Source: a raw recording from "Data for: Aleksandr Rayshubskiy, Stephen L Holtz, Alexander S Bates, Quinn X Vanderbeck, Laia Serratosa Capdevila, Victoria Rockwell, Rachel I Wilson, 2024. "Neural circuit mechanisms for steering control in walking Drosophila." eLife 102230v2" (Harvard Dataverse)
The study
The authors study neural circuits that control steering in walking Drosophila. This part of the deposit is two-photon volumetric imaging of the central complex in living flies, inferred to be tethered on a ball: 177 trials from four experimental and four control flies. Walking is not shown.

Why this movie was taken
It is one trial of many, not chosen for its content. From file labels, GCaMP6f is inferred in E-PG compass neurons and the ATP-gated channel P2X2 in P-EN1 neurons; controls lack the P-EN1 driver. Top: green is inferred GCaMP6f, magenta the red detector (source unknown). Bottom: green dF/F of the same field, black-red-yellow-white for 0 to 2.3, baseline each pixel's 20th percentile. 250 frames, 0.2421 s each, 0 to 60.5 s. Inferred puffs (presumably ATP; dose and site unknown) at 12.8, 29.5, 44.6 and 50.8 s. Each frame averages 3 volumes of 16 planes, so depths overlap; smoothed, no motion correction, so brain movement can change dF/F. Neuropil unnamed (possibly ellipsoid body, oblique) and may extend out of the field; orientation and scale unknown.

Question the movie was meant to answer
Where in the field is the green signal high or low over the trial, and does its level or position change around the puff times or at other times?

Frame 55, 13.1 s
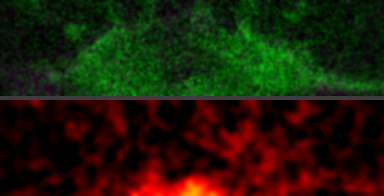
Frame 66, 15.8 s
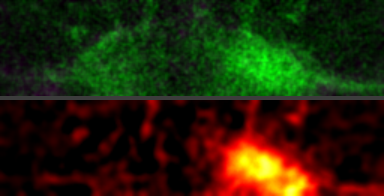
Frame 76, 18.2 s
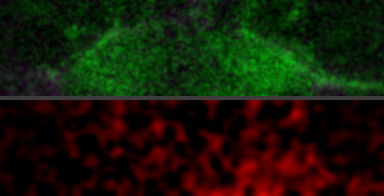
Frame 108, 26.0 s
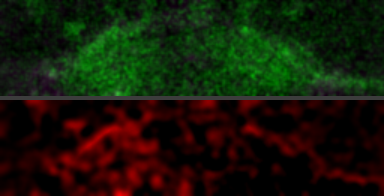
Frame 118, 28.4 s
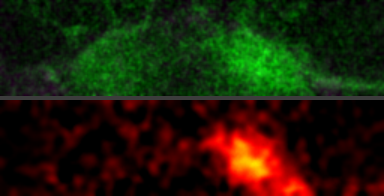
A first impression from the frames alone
Margin fibre peaks after the midline focus and outlasts it after all four puffs. Seen: after each puff the fibre brightens a few tenths of a second after the midline focus. It is still clear at 46.7 and 53.5 s while the focus shrinks or disperses. It lies well away from the focus, beyond an almost dark lobe interior. Inference: it may be a slower-filling E-PG neurite, a downstream labelled cell, or an off-target labelled neuron. A P-EN1 process would not show unless GCaMP6f leaks into it. The background does not explain this fibre.

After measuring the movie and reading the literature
Compass-neuron branch lights just after its wedge
When a chemical puff makes a fly's compass signal jump to a new spot in the brain, a thin nerve branch outside that spot lights up about a quarter of a second later, most likely because it belongs to the same compass cells.

What cannot be tested here comes first: the fibre is not traced, its cell type is not shown, and the lowest part of the ring lies outside the field. The claim covers one fibre in one fly over four puffs.

An ATP puff meant to excite P-EN1 cells moves the E-PG activity bump from the right of the ellipsoid body to the bottom midline. A thin fibre on the outer right margin then lights. It is a resolved arc in the mean image and brightens in 4 of 4 puffs. Its half-rise follows that of the focus by 0.25-0.32 s in 4 of 4, and correlation lags are 0.24-0.32 s. The title overstates the rest: the peak is later in 3 of 4, with one tie, and the response is clearly longer in 1 of 4. In the others it is about as long as the focus, or shorter.

Could the processing have made this? Each frame averages three volumes and collapses 16 planes. Plane order spans about 0.08 s, too little for a 0.27 s lag, but depths overlap and timing is interpolated from 0.24 s frames. Registration, the red detector and saturation do not explain it. Tissue just outside the fibre also rises weakly, probably blur.

The likeliest account is anatomical. Each E-PG cell occupies one wedge and sends processes to bridge and gall, so a newly active wedge should light its own outgoing neurites. The fibre follows the focus while the exit process follows the right lobe. It also follows the focus outside puffs, above shifted data, though mainly in the first 12 s. Two other experimental flies show outlying neurites that rise with the new bump. Across 30 neurite-events there, 23 lag by at least 0.12 s, 5 lag by less and 2 lead. Some strands have almost no lag against their best-matching patch. Two controls show no averaged puff response.

The cause of the lag is open. Slow calcium filling is an inference. Drift of the bump into a neighbouring or hidden wedge may explain part of it, although no visible patch matches the fibre at zero lag.

The source paper reports the bump jump and its repeated landing place and analyses eight sectors; the passages read do not mention fibres. The nearest opened paper, PMC5440168, gives the wedge-bridge-gall anatomy and gall responses. What remains is a small timing detail that single-plane data at full volume rate could settle.

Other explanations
A) The fibre serves an adjacent wedge reached later as the bump drifts; the lag is then bump movement. About 0.35 for at least part of the lag; still an E-PG neurite. For: left bottom columns lead and right ones lag the focus; the ring is cut at the bottom edge; reference choice changes lag in fly 19. Against: well-correlated visible patches all lead by 0.16-0.32 s, and a cross-validated sum of visible blocks is worse at zero lag (R2 0.80/0.64) than at one frame (0.90/0.84).
B) Downstream labelled or off-target 60D05 cell: about 0.12. For: later response, longer once. Against: wedge-matched neurites in two other flies. Needs tracing; not testable here.
C) P-EN1 process with leaked GCaMP: about 0.02. P-EN1 should lead, and the paper reports no GCaMP driver there.
D) Movement, blur or display as main cause: under 0.05. No shift at puffs, no red change, resolved arc, measured from the green panel and not the dF/F display. Blur may account for the rise just outside the fibre.
E) Direct ATP effect without P-EN1: under 0.05. Largest averaged change 0.19 and 0.24 in 2 controls against 2.2-3.9 in 3 experimental movies, although control fields differ.

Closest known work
Nearest: PMC5440168 (opened, passages). Each E-PG cell arborises in one ellipsoid-body wedge, one bridge glomerulus and the gall; 60D05 labels E-PG cells; E-PG responses to P-EN activation were imaged in the gall. Same: wedge-specific E-PG processes outside the ring, excited through P-EN cells. Left as new: the timing of one process against its own wedge after a P-EN1 puff, a detail and unexplained.
PMC12279373 (opened, passages): the same experiment and bump jump; no fibre-level analysis in the passages read.
PMC6664352 (opened, passages): calcium kinetics differ between compartments, with slower decay in larger volumes; mammalian neurons.
PMC6283239 (opened, passages): cell catalogue; nothing direct on this fibre.
PMC5529380, PMC5306390, PMC6150698: search listings only, not opened. Green et al. 2019, cited for the stimulation, was not found.

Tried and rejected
Movement: rejected by registration and red channel. Saturation: none in this focus; up to 13% of focus pixels in the worst fly 19 frame and 4% in fly 17, which could blunt peaks there. Zero-lag mixture of visible neuropil: worse than a one-frame lag. Propagation along the fibre: no clear ordered delay at points A-E. fly23_trial24: aligned at r 0.92, but no event (fibre fifth-highest value 0.21 against 1.13; r -0.10 with the focus), so uninformative. Exit-process lag: 2 of 6 chosen episodes gave no usable fit (r 0.28 and -0.10). Neurites in flies 17 and 19 were chosen because they rise after puffs, so their rise is not independent evidence; lag was not a selection criterion. One paper id could not be opened.

